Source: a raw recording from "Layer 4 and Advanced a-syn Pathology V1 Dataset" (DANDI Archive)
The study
Alpha-synuclein preformed fibrils (PFFs), which seed Lewy-like aggregates, were injected into mouse primary visual cortex (V1). Neuronal calcium was then imaged in vivo to follow activity in layer 4 (3-6 months after injection) and, in a different mouse line, at an advanced stage of pathology.

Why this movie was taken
It is a visual stimulation run (session 5mpi-DG01; DG is read as drifting gratings) in live Scnn1a-Cre:GCaMP8s mouse 1101, 5 months after injection. Whether this mouse got fibrils or was a control is not stated. Two-photon imaging shows GCaMP8s, targeted mainly to layer 4 excitatory neurons; it brightens when they fire and does not label aggregates. Left: fluorescence, fixed contrast. Right: dF/F in the same field against each pixel's 30th percentile in the clip, black 0% to white +81%; fine speckle is noise and embossed edges are tissue motion. The clip runs 0-59.6 s, 150 frames 0.4 s apart, each averaging 4 raw frames (10 Hz), so faster changes are blurred. It is an excerpt (raw frames 309-908 of 1500), rigidly aligned, smoothed and downsized. Stimulus times and spatial scale are not recorded; the view may be rotated or mirrored.

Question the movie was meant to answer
Which labelled neurons, if any, change in calcium signal during the visual stimulation run, when, and how are any changes distributed across the field?

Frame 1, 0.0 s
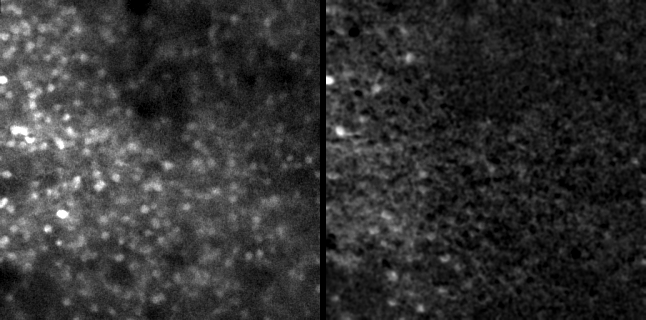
Layer 4 excitatory neurons of mouse visual cortex fill this field as small, closely packed cell bodies. They are the main cortical target of visual thalamic axons and pass that drive on, largely to layer 2/3. When such a cell fires, calcium enters through voltage-gated channels and binds GCaMP8s, so a brightening soma reports recent spiking. In healthy mouse V1, about 90% of layer 4 cells respond to at least some gratings (PMC7092962). Any one grating should still drive a scattered subset most strongly, because cells prefer different directions and retinal positions and mouse V1 has no orientation columns. The run asks how that recruitment looks 5 months after injection; aggregates are invisible here and this animal's treatment is unknown.

At this moment, activity is sparse. Two somata in the densely labelled region stand far above their own baselines in dF/F, and a handful of others there are modestly raised, while most neurons sit near rest. Several cells bright in raw fluorescence show little dF/F, so their brightness probably reflects high indicator expression or resting calcium rather than current firing. The dimmer side shows almost no events, but weaker expression or a differing depth could hide them. The dark patches are probably blood vessels or their shadows. Without stimulus times, the active cells could be grating-driven or spontaneous.

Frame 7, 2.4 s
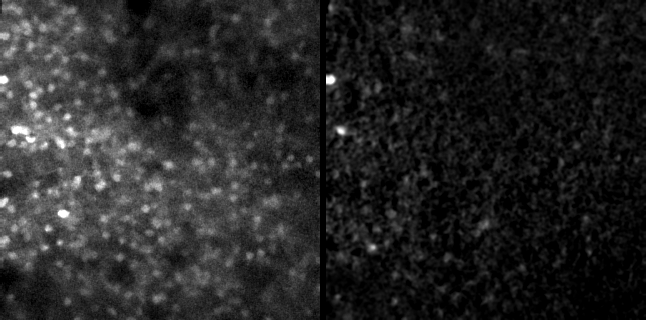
Layer 4 firing stays sparse, but which cells are active is changing. The two strongly active somata remain well above baseline throughout. GCaMP8s signal usually decays within about a second of spiking, so they are probably still firing, although a very large earlier burst could also leave a long tail. They do not move together: the one at the edge of the densely labelled region stays high, while its neighbour strengthens over the first second and is weakening by 2.4 s. A third soma, farther down the same region, begins to rise at about 1.2 s, is strongest at 2.0 s and then dims, consistent with a short burst. A weaker soma well apart from it, nearer the edge cell, rises and falls over the same second, and a third, deeper in the field, is faintly raised at 2.0-2.4 s.

Most of the modestly raised cells from the start return toward rest within one to two seconds, along with a diffuse haze around them. That haze could be fading activity in dendrites and axons, but tissue motion is evident early on and may explain part of it. The matched rise of separated cells at 1.2-2.0 s could reflect shared drive, though two or three weak events may also coincide by chance.

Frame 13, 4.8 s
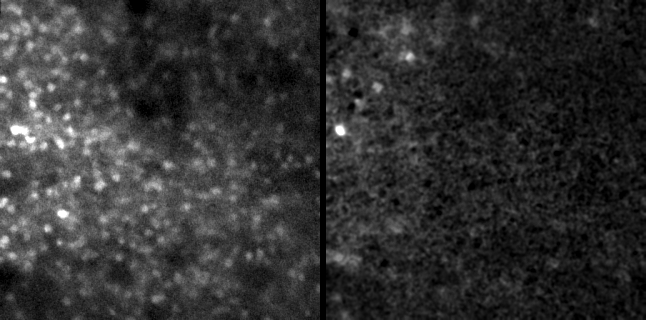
Firing passes from one layer 4 cell to others while the active set stays small. The soma at the edge of the labelled region fades stepwise after 2.8 s and is almost at rest by 4.8 s. That decline is slower than the indicator usually needs after a single brief burst, so its spiking probably tapered off. Its neighbour, which had been weakening, recovers from about 3.6 s and stays strong to 4.8 s. This renewed rise supports continued spiking rather than the long tail of one earlier burst. The short-burst cell farther down is back near rest by 2.8 s.

Two nearby somata strengthen almost together at 2.8-3.2 s and stay modestly raised, which could reflect shared input or coincidence. Another cell, farther into the field, becomes distinct at 4.8 s within a diffuse patch that began brightening around 4.4 s. It is one of the cells that were modestly raised at the start, so this is a second round of activity in the same neuron. The surrounding patch may be local neuropil activity, but motion or a small focus shift could contribute. The dimmer side still shows no clear events.

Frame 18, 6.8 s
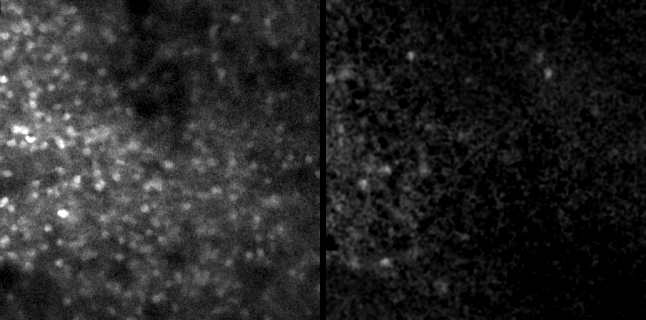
The layer 4 cell that re-emerged at 4.8 s fires a strong, brief burst: its soma peaks at 5.2 s, roughly 90% above its own baseline, then dims steadily and is only faint by 6.8 s. This fast rise and slower fall fits spiking that stops soon after the peak, followed by calcium clearance and indicator decay. The persistently active soma near the edge of the labelled region stays strong to about 5.6 s, then falls to a low level by 6.8 s, so its long period of firing has probably ended. One of the two somata raised since about 3.2 s is modestly strongest at 6.0 s, again out of step.

A diffuse rise spans the whole field at 5.2 s, then reverses. It is as large in the dark, vessel-like area as in the labelled tissue, so a background or out-of-plane change is at least as likely as shared neuropil input; tissue displacement follows at 6.4 s. At 6.8 s two somata on the dimmer side become visible, the first candidate activity there, alongside several weak cells in the labelled region. Because they appear just after that movement, their firing remains tentative.

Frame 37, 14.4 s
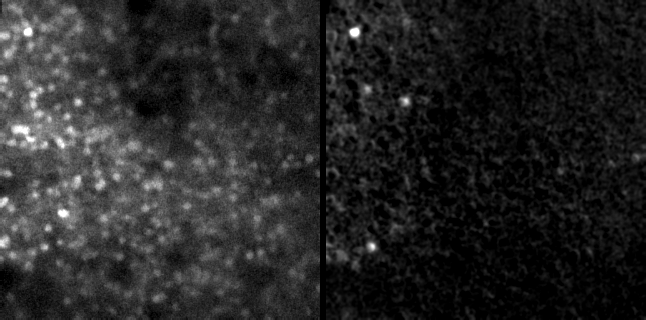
A new, small group of layer 4 cells takes over, and some keep firing for seconds. One soma in the densely labelled region is strong at 9.2 s, then falls gradually to a low level. A second nearby is faint at 9.2 s, builds to a peak at 12.8-13.2 s and is partly down by 14.4 s. A third, at the far end of that region, jumps from rest at 9.6 s to strongly raised at 10.0 s and still is at 14.4 s, brightening in raw fluorescence too. Four seconds outlasts usual GCaMP8s decay, so repeated spiking is likely. The long-active soma of the first 6 s is also modestly raised again from about 10.4 s. Their overlapping but staggered activity could reflect one stimulus with different tuning, or spontaneous firing.

Deeper in the field, a patch wider than one soma rises from 9.2 s, peaks near 12.0 s and is gone by 14.4 s, probably adjacent cells or local neuropil. At the opposite end of the labelled region, a soma and adjoining patch light up together at 12.8 s and fade as a neighbouring soma fires at 14.4 s.

One of the two dimmer-side candidates faded gradually through 9.2 s, which makes genuine activity more likely. The diffuse haze at 8.0 s remains ambiguous between neuropil and focus shift.

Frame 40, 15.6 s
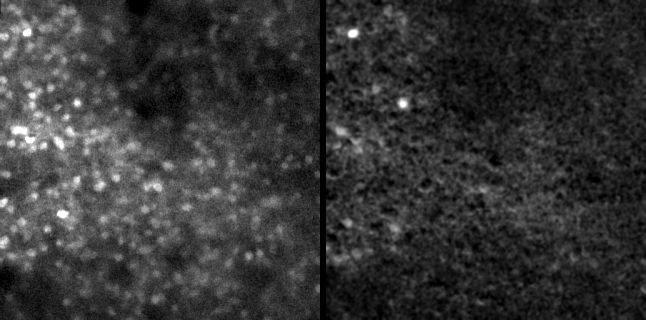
Three layer 4 cells that were active together now diverge, which points to separate spiking histories rather than one common response. The soma at the far end of the densely labelled region stays strongly raised, now for over 5 s, so it is probably still spiking. The cell that had built up to 13.2 s is lower at 14.8-15.2 s and rebounds sharply by 15.6 s, well above its surroundings, which suggests a pause and a second burst. The soma at the opposite end drops by 14.8 s and is almost at rest by 15.2 s, as expected after a brief burst.

A compact patch among the brightest resting cells is raised at 14.8-15.6 s. It lies exactly on the soma that was active through the first 6 s and has been modestly raised again since about 10.4 s, so it is a returning cell rather than a new one. Two weaker somata lower in the region also become visible, one of them clearly by 15.6 s.

At 15.6 s a diffuse rise covers the whole field, proportionally as large over the dark areas as over labelled tissue. That favours a background or out-of-plane change over shared neuropil input, and it may inflate the weaker somatic rises.

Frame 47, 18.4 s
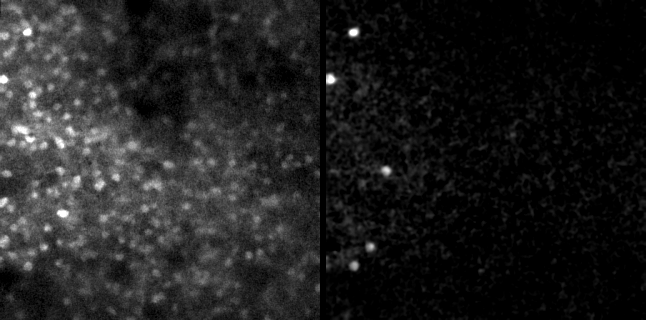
A new set of layer 4 cells starts firing as the previous set stops, in the tightest exchange so far. Three somata scattered along the densely labelled region, at rest at 16.4 s, begin rising at 16.8-17.2 s and are clear by 17.6 s. A fourth nearby is not part of that onset: it rose from about 16.0 s within a weak patch and was already near its plateau. The rebounding cell holds through 17.2 s and is gone by 18.4 s. A weaker neighbour beside it and two other separated somata fall over the same second. A shared drive such as one grating giving way to another could switch such scattered cells off and on together, but coincidence remains possible. One new cell shows a thin extension at 17.6-18.0 s, perhaps calcium in a proximal dendrite, though motion could smear it.

The far-end soma stays strong through the exchange, now for over 8 s, so its spiking is unusually sustained for this field.

At 18.4 s the diffuse signal drops abruptly everywhere, including over dark areas, without a matching loss of fine detail. A background or out-of-plane change is therefore more likely than synchronous neuropil silencing; the strong somata persist through it, supporting real firing.

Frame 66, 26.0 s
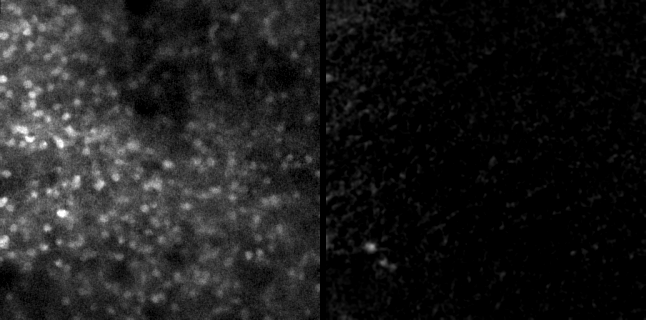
Layer 4 firing drops to its quietest stretch so far, because several active cells stop together. Three somata that were strong at 18.4 s are back near rest by 19.2-19.6 s, a fall that fits spiking ending and GCaMP8s signal decaying within about a second. Two of them had started together at about 17.2-17.6 s and the third earlier, so the shared offset supports a common drive, such as a grating ending, but cannot prove it. The third soma of the 17.6 s onset, at the edge of the region, keeps firing instead. It fades slowly, brightens again at 21.6-22.0 s and once more at 25.6 s, about 4 s apart each time, as a repeating stimulus could produce. The long-active far-end soma only winds down, staying faint to about 23.6 s. Few other cells replace them, apart from one brief mid-field soma at 21.6-22.0 s.

At 24.8-25.2 s a diffuse rise with crescent-shaped edges covers the opposite end and is hard to separate from tissue displacement. One soma within it holds its position and stays raised from 24.8 to 26.0 s, so it is probably truly active. By 26.0 s one of the cells that had gone silent is clear again beside it, firing anew.

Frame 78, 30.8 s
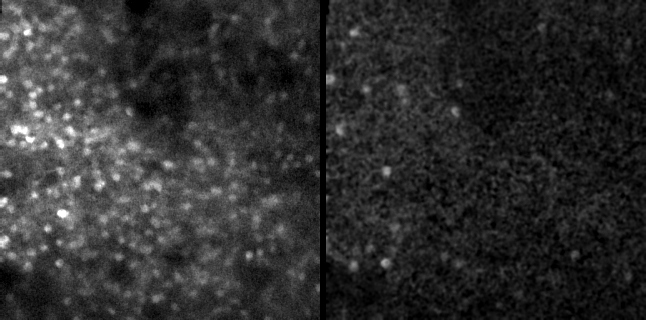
Layer 4 firing rebounds from its quiet spell and recruits the broadest set of cells since the 17.6 s group, in two steps. Activity is minimal at 27.6 s. By 28.4 s the far-end soma that had fired for so long earlier is strong again, a cluster at the opposite end is raised, and a few weak cells appear elsewhere. These dim by 29.2 s, some without fully stopping. A tighter second onset follows: three separated somata, in mid-region, at the edge and near it, rise together at 29.6-30.0 s. A cell bordering the large dark patch follows within 0.4 s, peaks at 30.4 s and brightens in raw fluorescence too. The mid-region and edge somata also started together at 17.6 s, and the edge cell's burst again falls about 4 s after its last. Repeated joint recruitment of the same separated cells fits a recurring stimulus, although spontaneous co-activation remains possible.

The soma raised at 24.8-26.0 s is raised again from 28.0 s at the same position. Away from the dense region, one soma is strong at 26.8-27.2 s and weakly raised to about 29 s, and a neighbour is raised from 28.4 s onward, so firing there looks genuine.

The diffuse rises at 28.4 and 30.8 s could be neuropil input or focus shift.

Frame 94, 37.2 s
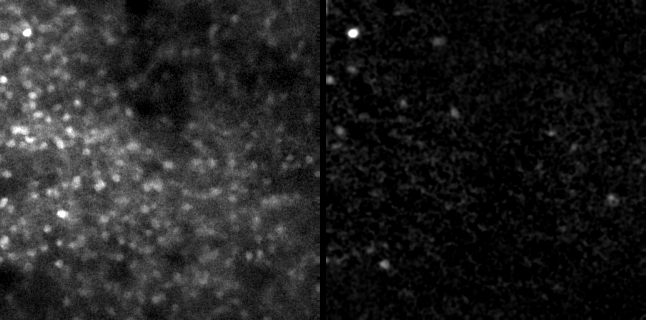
Layer 4 firing regroups around a familiar neuron, the far-end soma that fired for so long from 10 s. That cell, modestly active since 28.4 s, strengthens at 31.6-32.4 s, is very strong by 32.8 s and stays so through 37.2 s, brightening in raw fluorescence too; over 4 s at this level implies repeated spiking. The mid-region soma peaks at 32.4 s and fades gradually to near rest by 34.8 s, so the two overlap for about 2 s.

At 33.2-34.0 s four separated somata join: the cell bordering the large dark patch, the edge soma and one near it, and one at the opposite end of the labelled region. The first three also rose together at about 30 s and dimmed by 32.0-32.8 s, so the same cells are recruited twice about 4 s apart. That hints at shared input from a repeating or changing grating, though a small focus shift could have deepened the gap. The soma near the edge cell drops by 35.2 s, while another nearby rises at 34.8-35.6 s; the edge and dark-patch cells outlast both changes and weaken by 37.2 s, so their spiking is not identical.

The dark-holed pattern at 36.0 s reflects displacement, not silencing. A soma in the sparser region, visible then, persists at 37.2 s and is probably active.

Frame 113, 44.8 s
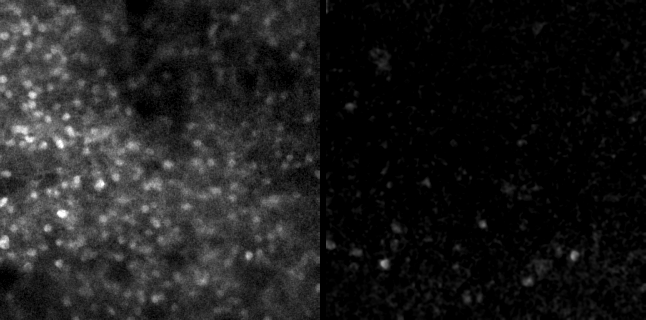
Layer 4 firing nearly dies out and then resumes as a group, followed by the clearest activity yet in the sparsely labelled part of the field. The dominant soma is still strong at 38.4 s but declines to a faint signal by 40.8 s. That is slower than GCaMP8s decay after a single burst, so its spiking probably tapered off. Most of its companions are already near rest by 38.4 s, and little else is active at 39.6-40.8 s apart from a cell at the field's edge, which motion might have exposed.

At 41.6-42.0 s four separated somata rise together. The strongest, already active at 37.2 s, is weak by 43.6 s and strong again at 44.8 s, suggesting separate bursts. A second, in mid-field, dips at 42.8-43.2 s and recovers by 43.6 s. The other two are the edge and mid-region somata that joined at 17.6 and 30 s, now weaker and gone by about 44 s. In the sparser region, one soma peaks at 43.6 s within a diffuse patch, perhaps its dendrites or local neuropil, and dims as a neighbour strengthens by 44.8 s. Regrouping of the same cells after a lull fits a repeating stimulus, with other cells following about 2 s later.

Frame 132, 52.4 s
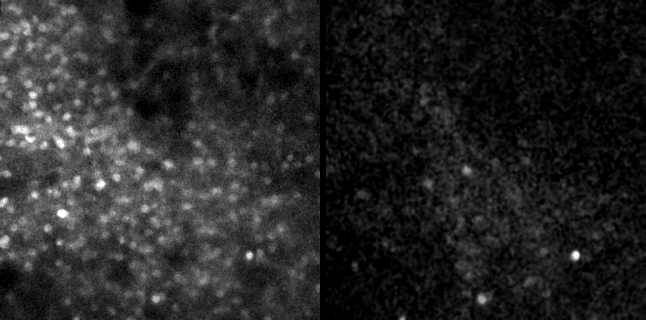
Layer 4 firing collapses again and then narrows to one dominant neuron. Most somata raised at 44.8 s are near rest by 46.0 s, including those beside the diffuse patch in the sparser region. The cell with repeated bursts is only faint then and silent by 47.2 s.

One soma in the sparser region, already raised at 44.8 s, dips at 46.0-46.4 s, begins recovering by 46.8-47.2 s and is intense by 48.0 s, brightening in raw fluorescence too. It roughly doubles its baseline fluorescence by 49.2 s, then declines steadily, losing about a third of that rise by 52.4 s. So repeated spiking is likely, at a falling rate or with adaptation. A second soma, well apart, appears at 48.0-48.4 s, peaks at 48.8 s, weakens by 50.0-51.2 s and partly recovers by 52.4 s. Their close onsets could reflect shared drive such as a grating, but they sustain firing differently.

By 52.0 s two mid-field somata emerge, one of which was also briefly raised at 49.2 s, and at 52.4 s a diffuse rise spreads through part of the labelled tissue, possibly neuropil input. The more uniform haze at 50.0 s also covers dark areas, favouring a focus or background change.

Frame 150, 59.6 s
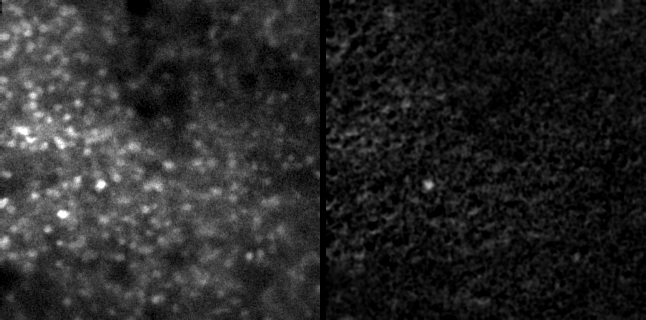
Layer 4 activity passes from the dominant neuron in the sparser region to one mid-field neuron, then wanes. The mid-field soma, only faintly raised at 52.4 s, grows slightly by 53.6 s, jumps at 54.0-54.4 s and stays intense to 57.2 s, also brightening in raw fluorescence. That plateau outlasts usual GCaMP8s decay, so it probably spiked repeatedly before tapering off through 59.6 s. Its mid-field partner is gone by 54.8 s, so their joint appearance did not lead to shared sustained firing. A small patch beside the intense soma at 54.8 s fades by 56.0 s, perhaps a neighbouring cell or its own dendrite.

The formerly dominant neuron weakens by 54.4-54.8 s, recovers slightly at 55.6-56.0 s and is nearly silent by 59.6 s, suggesting a late extra burst. The textured pattern at 59.6 s is tissue displacement.

Across the clip, small, scattered, changing sets of cells fire, and their onsets recur with a period of 4.0 s. Three other visual runs of this dataset share that period and two spontaneous runs lack it, so part of this firing is probably driven by the stimulus cycle. Without stimulus times or treatment identity, grating preferences and pathology effects cannot be established.

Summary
Layer 4 excitatory neurons relay thalamic visual drive into the cortical circuit. When they spike, calcium enters and GCaMP8s brightens. Throughout this minute, small, scattered sets of cells fired while most labelled neurons stayed near rest. Two somata dominated at 0-2.4 s, and activity then passed between individual cells. From 10.0 s, one far-end cell stayed strongly active for about 9 s. At 17.2-18.4 s three separated cells switched on while several others stopped; two of the new cells and an earlier one were silent by 19.6 s. After a quiet spell to 27.6 s, a broader set was recruited from 28.4 s, with grouped onsets at about 30.0 s. Many of the same cells fired again at 33.2-34.0 s, and the far-end neuron dominated once more at 32.8-38.4 s. Lulls at 39.6-40.8 s and 46.0-47.2 s each gave way to other activity, including a cell in the sparsely labelled region (48.0-52.4 s) and a mid-field cell (54.4-57.2 s) that was still fading at 59.6 s. Diffuse rises and falls were often as large over dark areas as over labelled tissue, so many were probably not neuropil activity.

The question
The movie answers much of this. A minority of labelled neurons change their calcium signal. The changes are scattered single somata, mostly in the densely labelled region (0.0, 18.4 and 37.2 s), with fewer in the sparse region (6.8, 37.2 and 48.0-52.4 s). Weaker labelling or a different depth could explain that bias. Onsets are not random in time: across somata they recur with a period of 4.0 s, also after motion correction and subtraction of local background. Three other visual runs, from this mouse and two others, share that period, and two spontaneous runs lack it. Part of the firing is therefore probably locked to the stimulus, either to a 4 s trial cycle or to a slow drift cycle. Without stimulus times, no cell can be assigned a grating, and individual long events may be spontaneous. Without treatment identity, nothing here bears on alpha-synuclein pathology.

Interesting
1. The same neurons are recruited repeatedly, in step with the rhythm. The soma at the field's edge starts a burst near 17.6, 21.6, 25.6, 29.6 and 42.0 s and rises again at about 33.2 s; separated companions join it at 17.6, 30, 34 and 42 s. Other cells tend to start about half a cycle away (15.6, 43.6 and 48 s), perhaps because they follow another phase or the stimulus offset. I am confident of the recurrence, less so of the phase groups. Stimulus logs would test both.

2. Firing durations differ widely: the cell peaking at 5.2 s fires briefly, while others stay raised for 4-9 s, across more than one 4 s cycle. The long signals probably mean repeated spiking, from prolonged drive or hyperexcitability, though slow calcium clearance is possible. I am moderately sure. Unaveraged traces, spike inference and targeted electrophysiology in fibril and control mice would help.

3. A few somata remain very bright with little dF/F, one of them bright enough to saturate the fluorescence display almost throughout. They may overexpress the indicator, have raised resting calcium, or fire tonically, which a percentile baseline would hide. The brightness is certain, the cause is not. Post hoc staining for indicator level and aggregates, with lifetime-based calcium imaging, could separate these.

